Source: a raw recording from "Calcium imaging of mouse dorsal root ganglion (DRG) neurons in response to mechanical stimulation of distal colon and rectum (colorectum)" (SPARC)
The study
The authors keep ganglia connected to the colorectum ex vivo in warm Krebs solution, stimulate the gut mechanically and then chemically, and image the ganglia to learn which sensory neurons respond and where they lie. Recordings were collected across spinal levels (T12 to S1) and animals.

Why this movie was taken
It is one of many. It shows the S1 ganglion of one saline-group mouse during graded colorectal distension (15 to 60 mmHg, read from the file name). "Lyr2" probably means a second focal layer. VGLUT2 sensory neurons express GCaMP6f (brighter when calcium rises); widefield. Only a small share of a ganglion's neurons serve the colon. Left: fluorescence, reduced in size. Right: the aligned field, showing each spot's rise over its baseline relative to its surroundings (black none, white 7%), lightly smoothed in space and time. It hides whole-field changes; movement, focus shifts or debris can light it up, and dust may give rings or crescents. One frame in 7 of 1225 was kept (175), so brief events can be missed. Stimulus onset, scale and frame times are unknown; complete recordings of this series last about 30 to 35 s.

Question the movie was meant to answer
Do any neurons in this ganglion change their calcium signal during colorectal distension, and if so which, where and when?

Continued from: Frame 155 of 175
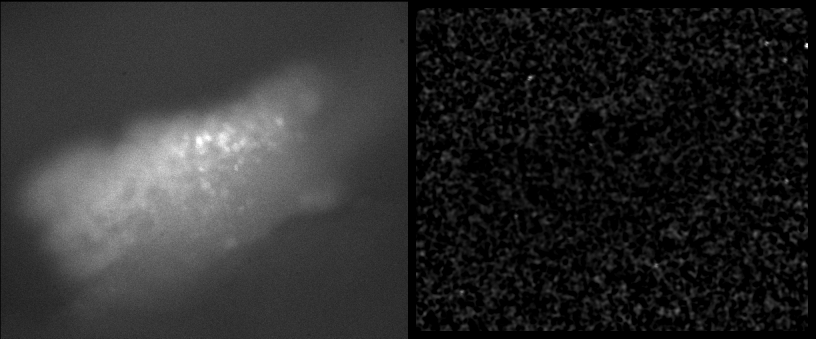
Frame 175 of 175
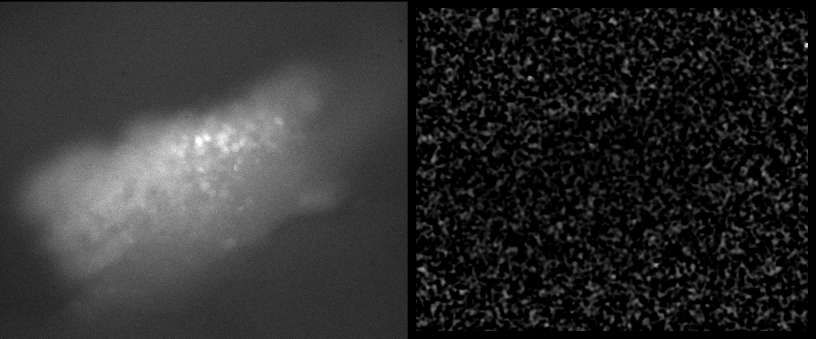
Both neurons stay silent to the end of the recording, with the ganglion still at rest. No soma-wide patch returns over the first neuron's site near the ganglion's edge from frame 155 to 175, so its pause since about 133 lasts roughly 8 s if the recording has the usual length. That is over three times its earlier longest gap, which makes chance spacing of spontaneous spikes less likely, although a very small rise could have been missed. The end of distension is the simplest explanation; adaptation or waning excitability after repeated stretch could add to it. The coarser grain at 175 appears inside and outside the tissue alike, so it is noise, probably from less time-smoothing at the end.

Over the whole movie, one neuron fired repeatedly from the first stretch to the last, in all four holds and between some of them, without firing more at higher pressure. A neighbour rose once, near frames 27 to 41, late in the first hold and past its release. The bright cluster never showed a convincing transient. The first cell is a probable low-threshold distension responder; the second is active but not shown to follow stretch.

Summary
Sensory neurons in the S1 ganglion carry gut stretch signals to the spinal cord. Spikes let calcium into the soma, which brightens GCaMP6f for about a second. Times assume about 0.2 s per kept frame.

The ganglion's own movement probably reveals the stimulus. It slid in one direction, held, and sprang back four times, near frames 8–31, 40–64, 73–97 and 106–129. Each hold lasted about 24 frames and was larger than the last, like the 5 s steps of earlier work [PMC6513768]. A shear recording from another ganglion shows no such staircase.

Only two neurons visibly responded. One near the ganglion's long edge, beside the bright cluster, showed transients of about 3–5%, peaking near frames 11, 17, 27, 48, 54, 72, 78, 93, 113 and 125, with weak ones at 35 and 66. It was silent before the first slide and after the last release. A neighbour toward the interior rose once, from frame 27, peaking at 32–33 and nearly gone by 41. The bright cluster showed no convincing transient.

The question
Yes for calcium change; probably for one distension responder. The first neuron fired in all four holds (three, two, two and two transients), beginning within a few tenths of a second of the first slide. See frames 17, 54, 78, 93, 113 and 125; frames 5 and 175 show no patch. It also fired between steps (72, weakly 35 and 66), and not more at higher pressure. The second neuron, clearest at 32, rose across the first release and ignored higher steps, so it is not shown to be a responder.

Pressure is inferred from tissue movement, not recorded. The quiet baseline before the first slide is only about 1.5 s, so loosely timed spontaneous firing cannot be excluded. The rise at 66 coincides with a release and is doubtful. Sparse sampling and one focus could hide other responders.

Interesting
1. The first neuron answers from the lowest step but does not grade its firing. It may be a low-threshold afferent that signals stretch but encodes its strength poorly, or adapts between steps. In another recording of this ganglion at a second focus, its site shows weaker rises during the same staircase and none after it. My confidence is moderate. Recording pressure together with calcium, with steps in shuffled order, would test it.

2. Its transients are the size reported for single action potentials in this preparation (about 3% or more) [PMC6513768], so each may be one spike or a few, not a long burst. I am fairly confident of low rates, less of spike counts. Full-rate imaging would settle this.

3. The neighbour's signal climbed while the first neuron's fell (frames 28–31), so they are probably two cells firing separately. In the second recording, a cell at the neighbour's position rose once, about 7 s after the last release, which favours spontaneous firing. Longer unstimulated recording would test that.

4. The brightest somata stayed quiet while a cell that barely stood out was active. Resting brightness may reflect reporter level or depth, or these cells may not serve the colon. Retrograde colon tracing and a final potassium depolarisation would show which cells serve the gut and can report calcium.

